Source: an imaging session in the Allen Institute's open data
# Busiest on a blank screen: inhibitory neurons in one column of mouse visual cortex

Inhibition in sensory cortex is usually pictured as rising in step with the stimulus. In this patch of primary visual cortex, most inhibitory neurons did the reverse. Four in five were more active in front of a plain grey screen than in front of a strong moving pattern. Only about one in seven was excited, and that minority divided by speed: one group answered mainly slow motion, while another, found only below 200 µm, answered fast motion best.

Speed also changed how the whole network behaved. Fast motion pushed the majority down furthest, but they began to recover as soon as it stopped. Slow motion held them down for about a second longer and, when the mouse sat still, often set the cells pulsing together four times a second.

## The circuit and the experiment

Cortical inhibitory neurons, or interneurons, come in several families. Parvalbumin (PV) cells inhibit the cell bodies of excitatory neurons, and somatostatin (SST) cells inhibit their dendrites. VIP cells mainly inhibit other interneurons, especially SST cells, which inhibit them in return. Lamp5 cells and the rarer Sncg cells lie mostly in the upper layers. Because the families inhibit one another, a stimulus that excites one can silence the next.

In this seven-month-old male mouse, the fast calcium indicator jGCaMP8s was targeted to all inhibitory neurons. A two-photon microscope followed 548 of them in a column 400 µm wide, at eight depths from 39 to 333 µm, roughly from layer 1 to the border of layer 4. Each depth was imaged about 11 times a second. Activity is given as ΔF/F, the fractional rise in a cell's fluorescence above its own baseline, so zero need not mean silence. Light from the surrounding mesh of inhibitory axons and dendrites, the neuropil, mixes with that of the cells, and most of it was subtracted. The families carried no separate labels, and excitatory neurons were invisible.

The mouse watched passively, with no task. It saw 1,091 drifting gratings in eight directions, each lasting two seconds and followed by one second of grey. Two blocks varied contrast from 5% to 80% at a drift rate of one cycle per second (1 Hz). Two others varied the rate from 1 to 15 Hz at 80% contrast, called "strong" below. There were also 29 blank trials and, halfway through the hour, six minutes of grey. The logged grating times ran 20 seconds early and were corrected, and the order of contrasts and rates was inferred and checked against the responses. The mouse was free to run but did so only 6% of the time.

## Most interneurons are suppressed by gratings

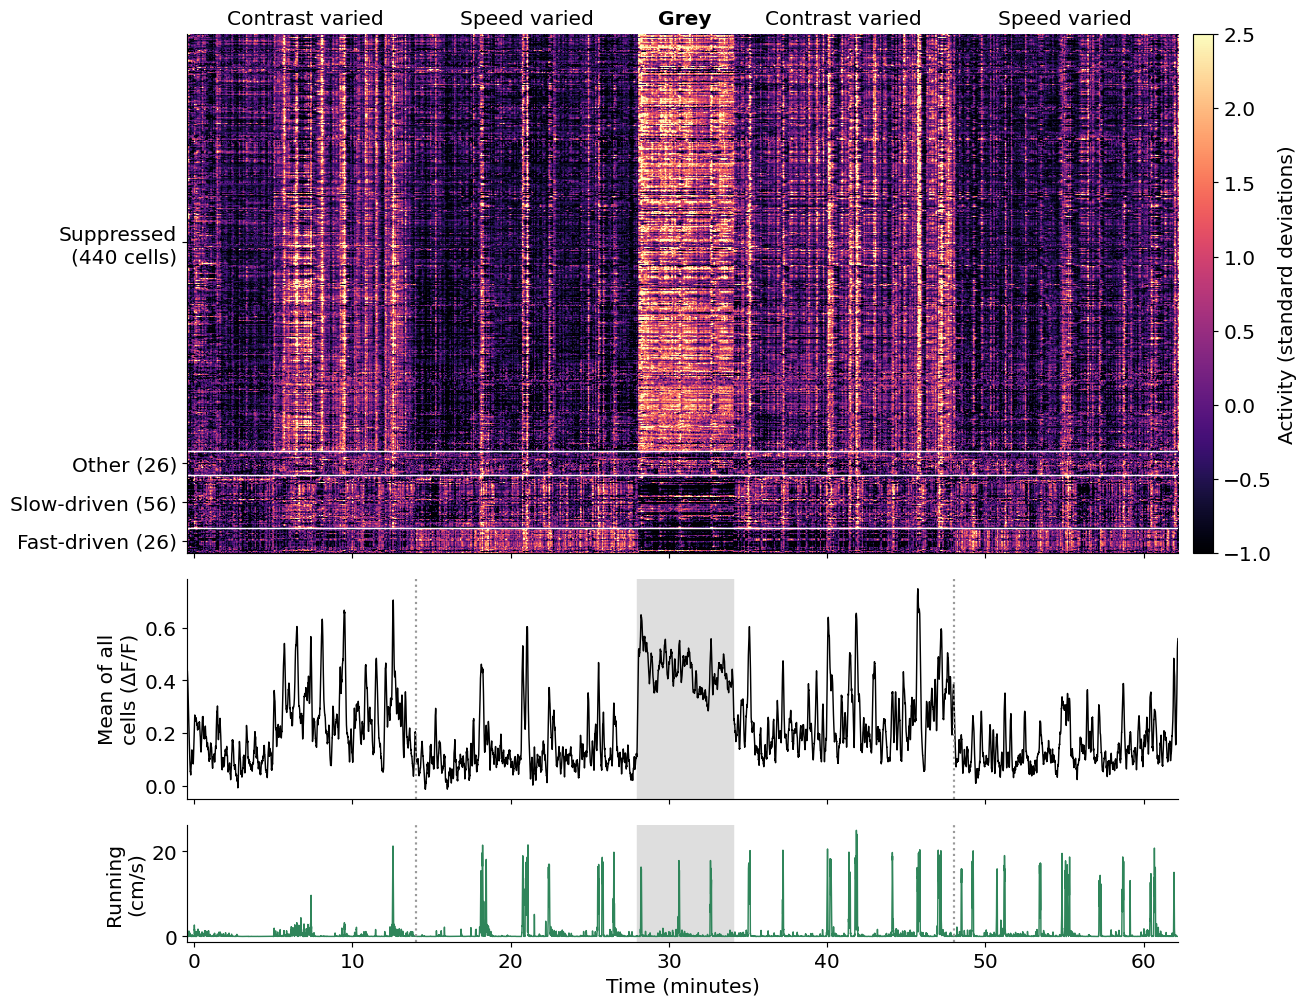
The grey interval is the bright stripe in the middle of the session. When the gratings stopped, the population climbed within a few seconds and stayed high. With the mouse still, the cells averaged 0.43 ΔF/F on the long grey screen and 0.10 during strong gratings.

The same thing happened in miniature on blank trials. Compared with these blanks, 440 of the 548 cells (80%) were suppressed by strong gratings. They made up 89% of cells in the upper four depths and 71% in the lower four, a gap that narrows if less neuropil is subtracted. Their activity fell steadily with contrast, from 0.40 on blanks to 0.35, 0.33, 0.28, 0.22 and 0.16 as contrast doubled from 5% to 80%. Few were hiding a favourite stimulus: 376 of the 440 stayed below their blank level even for their best strong grating, chosen on separate trials.

The suppression was dependable. All 380 cells that were clearly suppressed in the first half of the session were again below their blank level in the second. Leaving out running trials gave 442 suppressed cells. The neuropil dimmed too. Yet 408 cells were still suppressed when it was subtracted in full, and the group included 78 of the 81 cells that stood out most brightly from it.

The high grey level may depend on earlier stimulation or on arousal. It eased from 0.48 in the first minute to 0.42 in the last. The 25 seconds before the very first grating showed only 0.16, although the baseline was still settling then, and that first strong grating raised the cells that later ones suppressed. During the faintest gratings these cells averaged 0.19 in the first five minutes but 0.42 in the next nine, when the mouse fidgeted more. Higher contrast lowered them in both periods.

Other work predicts some suppression, but hardly this much. VIP cells are suppressed by large, high-contrast gratings (Millman et al., 2020, eLife). Bugeon et al. (2022, Nature) found Sncg cells uniformly suppressed, but the other families mainly excited. Their gratings were finer and lasted half a second. Duration may matter, because only about 150 cells here were measurably suppressed in the first half second of a strong 1 Hz grating. A majority of 80% is unlikely to be VIP and Sncg cells alone. Either prolonged gratings also turn down other families, or labelling and detection favoured the suppressed ones.

## The excited minority divides by speed and depth

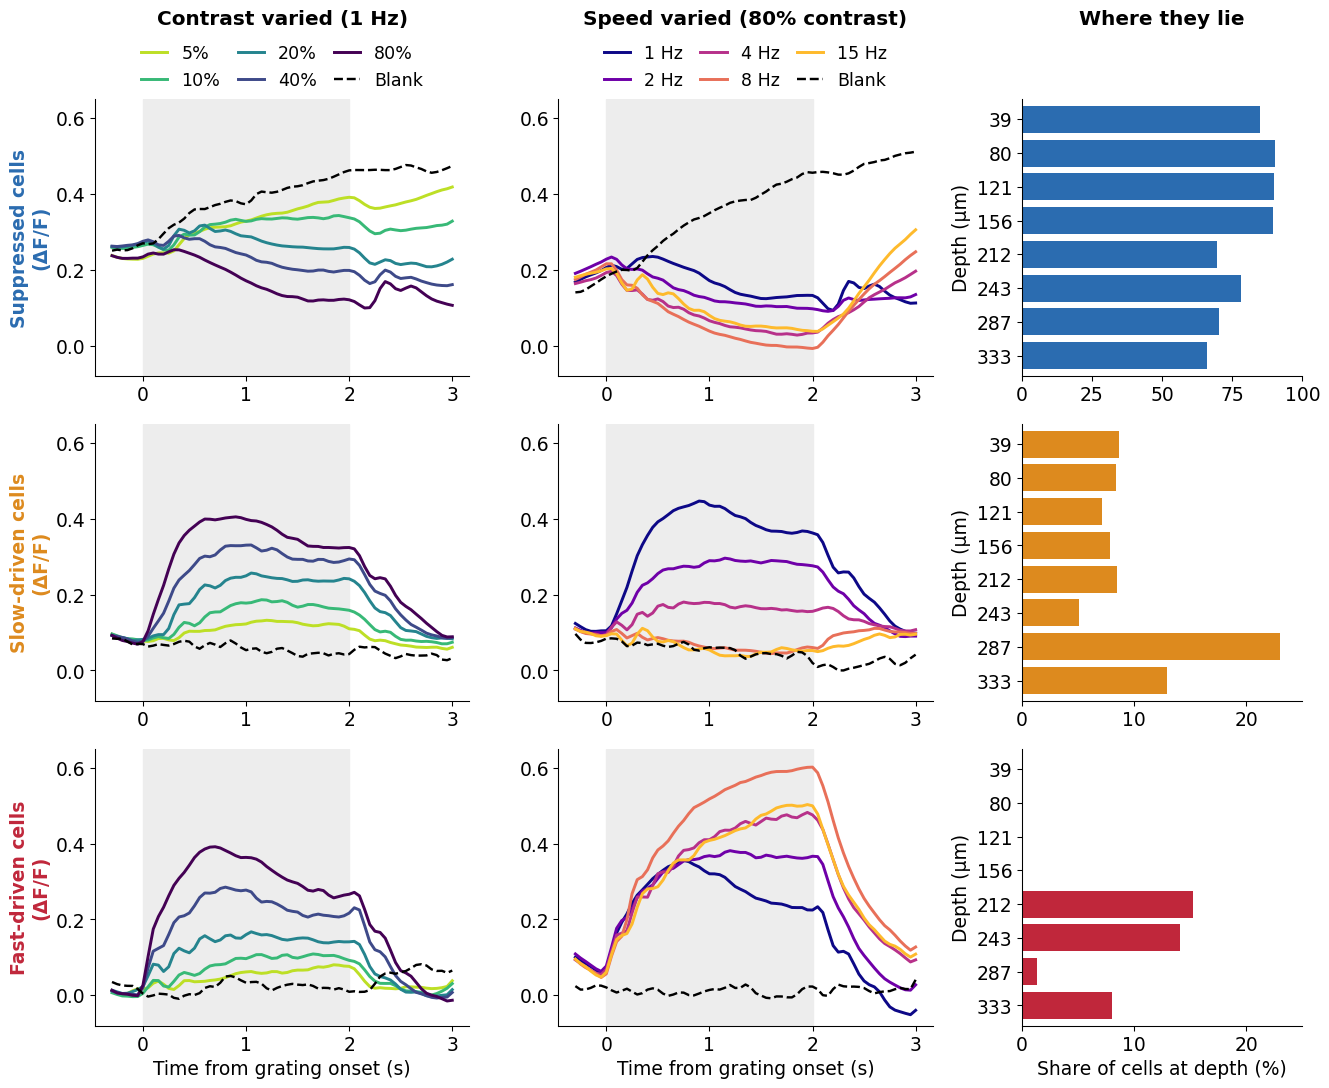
Gratings excited 82 cells (15%), about half of them strongly enough to show before any neuropil was subtracted. They sat near their baseline on the grey screen and grew more active with each step in contrast, mirroring the majority. At 1 Hz they looked much alike. Faster motion pulled them apart.

Fifty-six slow-driven cells lost their response as the grating sped up. They averaged 0.40 at 1 Hz, 0.17 at 4 Hz and 0.06 at 8 Hz, barely above their blank level of 0.05. Fifty-one of them preferred the slowest rate offered. They occurred at every depth and were commonest at 287 µm.

Twenty-six fast-driven cells kept at least half their response at high rates, and most gained. They averaged 0.29 at 1 Hz and 0.53 at 8 Hz, and 21 preferred 8 or 15 Hz. Their response to a slow grating sagged after the first second, whereas their response to a fast one kept building until it ended.

The fast-driven cells had an upper boundary. There were none among the 275 cells at 156 µm or above. Twenty lay at 212 and 243 µm, where they made up 15% of the interneurons, and six lay deeper. Either half of the session, taken alone, picked out 24 such cells, all of them deep. Fourteen brightened clearly even before any neuropil was subtracted, while the tissue around them was dimming. These surest cases all lay at 212 or 243 µm. The rest depend on the subtraction, which adds a few shallow candidates if applied in full.

The line between the two groups is a cut through a continuum, but the depth pattern suggests different inputs. A reasonable guess is that cells in lower layer 2/3 receive a fast signal from the thalamus or layer 4 that does not drive the interneurons above them. They might be PV cells. The slow-driven group may include SST cells, which are known to favour large, high-contrast gratings, though its most superficial members probably belong to another family.

## Fast motion suppresses more deeply, slow motion delays recovery

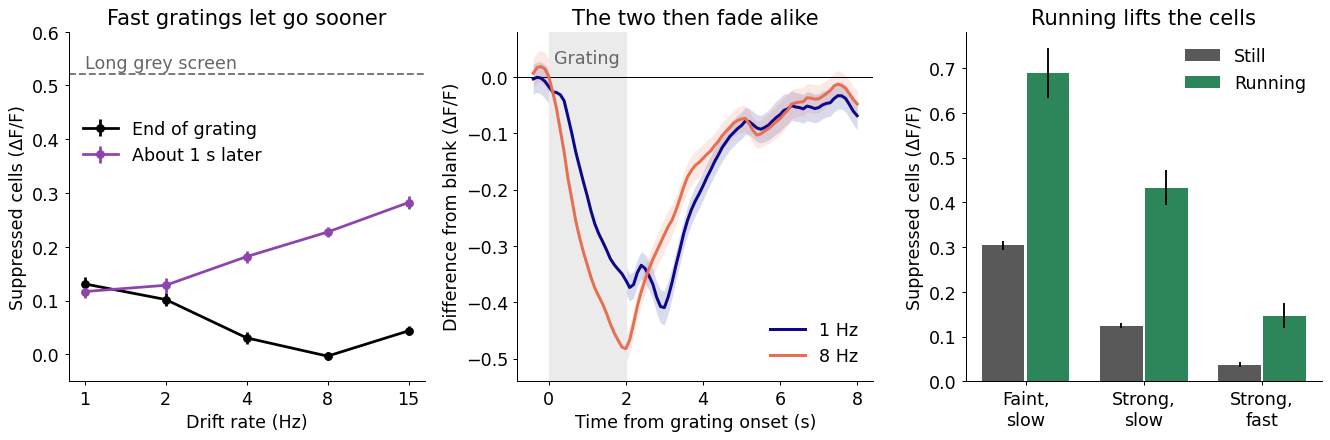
The suppressed cells were pushed lowest by 8 Hz, the rate that best excited the fast-driven cells. This was the most suppressive rate for 308 of the 440. By the end of such a grating the group had fallen to zero ΔF/F, but one second later it had climbed to 0.23, nearly halfway to its grey level. A 1 Hz grating lowered the group only to 0.13, yet one second later, after a brief rebound, it was still at 0.12 (left panel).

The ranking of the two stimuli therefore reversed after they ended, and it did so in 299 individual cells. Fast gratings did not simply rebound more because they had pushed further. On trials that ended at about the same level, the cells regained 0.17 after 8 Hz and 0.02 after 1 Hz.

The difference was short-lived (middle panel). Three seconds after a grating ended, the group lay about equally far below its level after a blank, by 0.10 for 1 Hz and 0.09 for 8 Hz. A similar tail appeared when contrast varied: 46% of a grating's effect remained after three seconds and 21% after six. This need not be a memory in the circuit. The calcium signal of these cells took about a second to fade, and allowing for such a lag removed most of the tail. The delayed recovery after slow gratings remained.

Two mechanisms may be at work. During fast motion, the fast-driven cells may inhibit the majority directly. Across 185 trials with the mouse still, the more they responded to a given grating, the lower the suppressed cells above them fell (correlation −0.48). A shared visual input could produce the same pattern, and neuropil subtraction could inflate it. Without subtraction, the correlation was −0.26 for the 14 surest cells and near zero for all 26.

The matching idea for slow motion, that slow-driven cells inhibit the majority, found no such support. The two groups tended to rise and fall together from trial to trial (+0.29, or about +0.1 with the neuropil fully subtracted). If anything, the directions that best excited the slow-driven cells suppressed the majority least. And the slow-driven cells were back at their starting level a second after the grating, while the suppression continued.

Slow gratings may instead wear down an excitatory drive that the interneurons share, through adaptation or weakening synapses. Even the fast-driven cells dipped slightly below their blank level after a slow grating, though neuropil light could explain so small a dip. A slow form of inhibition acting through GABA-B receptors would also fit. Neither mechanism was measured.

## Slow gratings set the network pulsing at 4 Hz

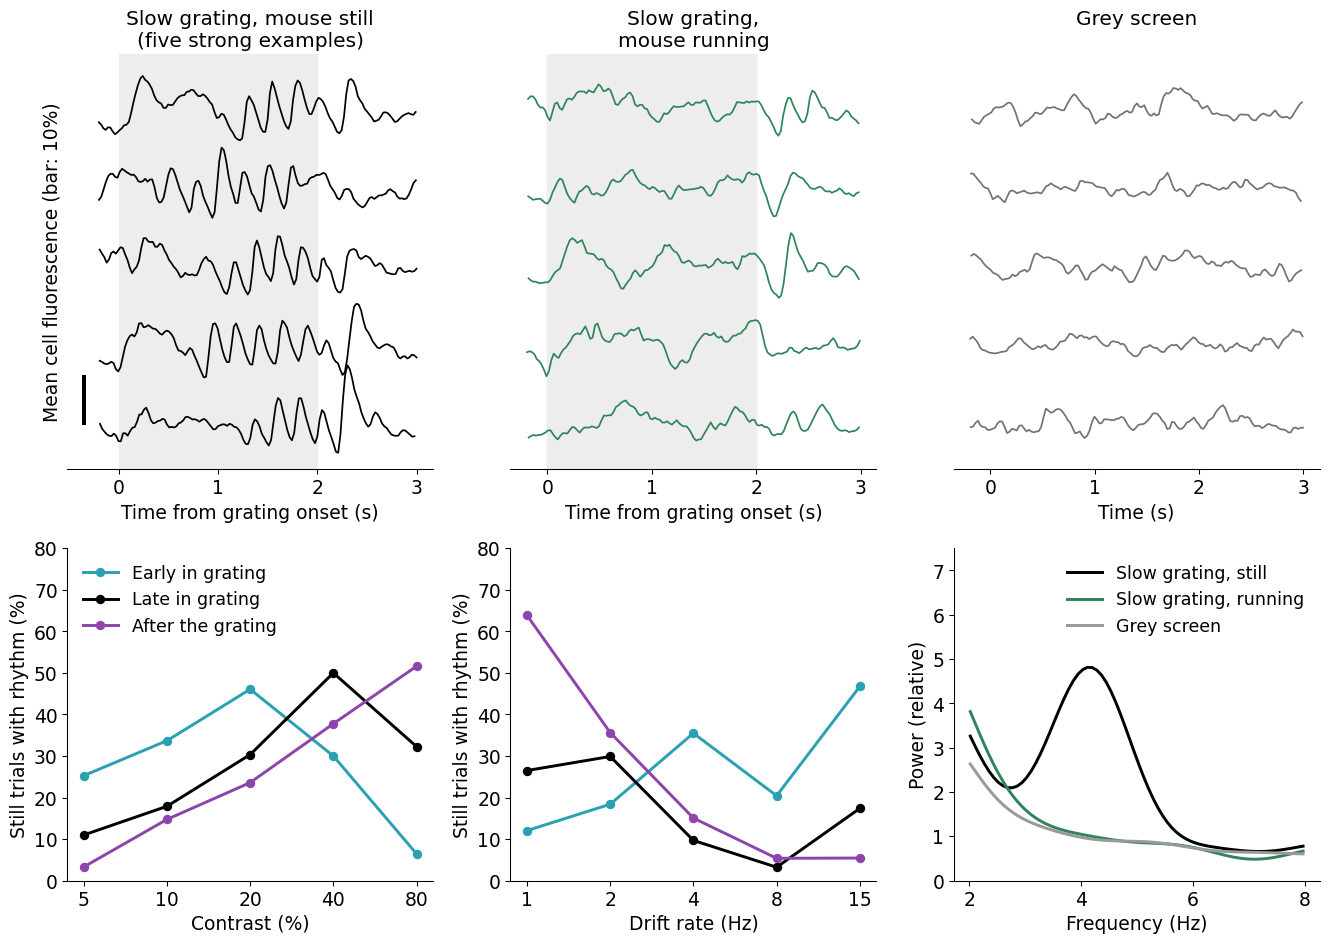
On many trials the population broke into a train of regular pulses about a quarter of a second apart. A trial counts as rhythmic here when its 3–5.5 Hz power exceeded that in 99% of the grey-screen period. With the mouse still, this happened late in the grating on 150 of 442 trials (34%) with drift rates of 1–2 Hz and at least 20% contrast. It happened on 10–18% of trials with fainter gratings or at 4 or 15 Hz, on 3 of 93 trials at 8 Hz and on none of the 29 blanks. The grey screen, where the cells were most active, produced no peak at this frequency.

The brain supplied the beat. The median frequency was 4.1 Hz for a strong 1 Hz grating and 4.4 Hz for a 2 Hz grating, so it barely followed the stimulus. These late pulses also fell at different moments on different trials, which makes them vanish from an average.

The end of a grating did fix their timing. After 57% of strong 1 Hz gratings in the still mouse, the population dipped at 0.23 seconds and then peaked at 0.35 and 0.61 seconds. The onset of a 15 Hz grating set off similar ringing on 47% of trials.

Stronger gratings postponed the rhythm. In the first second of a grating it was commonest at 20% contrast (46% of trials) and rare at 80% (6%). Late in the grating it was commonest at 40% contrast, and after the grating it was commonest at 80%. One reading is that the circuit oscillates within a middle range of drive, which a strong stimulus enters only as its effect fades.

The rhythm ignored the division between excited and suppressed cells. In all, 488 cells pulsed in step with it and none against it, and the pulses were about twice as large at the deepest levels as near the surface. Much of this signal, including its growth with depth, was shared with the neuropil, but 331 cells remained in step after that was fully subtracted.

Running removed the sustained rhythm, which appeared on none of 41 running trials, although a smaller dip and rebound could still follow the grating. That argues against a movement artefact. The suppression did not need the rhythm either: suppressed cells fell to about the same level, 0.09, on trials with and without it.

It resembles the visually evoked 3–5 Hz oscillation described in the membrane potential of mouse visual neurons (Einstein et al., 2017, Journal of Neuroscience), a rhythm that has been tied to the loop between thalamus and cortex (Nestvogel and McCormick, 2022, Neuron). Rhythmic thalamic input would explain why the pulses grow towards layer 4 and recruit all three groups together. Familiar stimuli can promote a similar rhythm (Gao et al., 2021, Journal of Neuroscience), but here it did not grow over the hour.

## Running raises all three groups

The mouse ran in 37 short bouts, typically six seconds long. Running raised activity in 482 cells (88%) and lowered it in 21. The share that rose increased with depth, from 65% in the most superficial plane to at least 95% from 243 µm down.

Vision moved the groups in opposite directions, but running moved them the same way. Slow-driven cells went from 0.35 to 0.63 during strong slow gratings, and fast-driven cells from 0.44 to 0.75 during fast ones. The suppressed cells rose too, by an amount that depended on the stimulus (right panel of the third figure). They gained 0.39 during faint gratings and 0.31 during strong slow ones, which lifted them to about the blank level of the still mouse. During fast gratings they gained only 0.11. Each of these values rests on 11 to 17 running trials.

The simple account in which running excites VIP cells and thereby silences other interneurons finds little support here, since so few cells fell. That account is already known to fail during visual stimulation (Dipoppa et al., 2018, Neuron). A broad arousal input fits better, with fast gratings perhaps holding the majority too far below firing threshold to benefit much from it. The population also swelled at times when the mouse barely moved. Arousal is the likely cause, but no pupil or eye measurements were available to test it.

## The groups persist without a stimulus

On the grey screen, with the mouse still, pairs of cells at different depths were weakly correlated, at about 0.10. The pairs that fluctuated together there tended to be the pairs that fluctuated together from trial to trial during gratings. The two patterns correlated at 0.53, against at most 0.08 when cell identities were shuffled.

The visual groups could be seen in this spontaneous activity. Correlations averaged 0.12 among suppressed cells and 0.16 among fast-driven cells, but only 0.05 between suppressed and excited cells. The separation of suppressed from excited cells appeared only once shared neuropil light was removed. Cells with similar visual responses probably share inputs that remain active at rest. The groups were not anticorrelated, however, so the resting circuit did not behave as a seesaw. Their opposition needed a stimulus.

Hardly any cell was indifferent to the screen. The 26 cells outside the three groups all still varied with the kind of grating shown, as did 546 of the 548 overall. Neuropil light may contribute to the weakest of these effects, and wholly silent cells could have gone undetected.

## What this column suggests

For most of these interneurons, at least after the first few minutes of viewing, a grey screen is an active condition. A grating appears to transfer inhibition from a large, steadily active population to a small, stimulus-driven one. Slow gratings recruit both excited groups, whereas fast ones recruit mainly the deep group.

This is one session in one mouse, and calcium signals do not reveal how much inhibition the excitatory neurons received. A few strongly firing cells could outweigh many quiet ones. The clearest prediction concerns the fast-driven cells of lower layer 2/3. If they impose the suppression, silencing them should release the interneurons above during fast motion and leave the delayed recovery after slow motion intact.

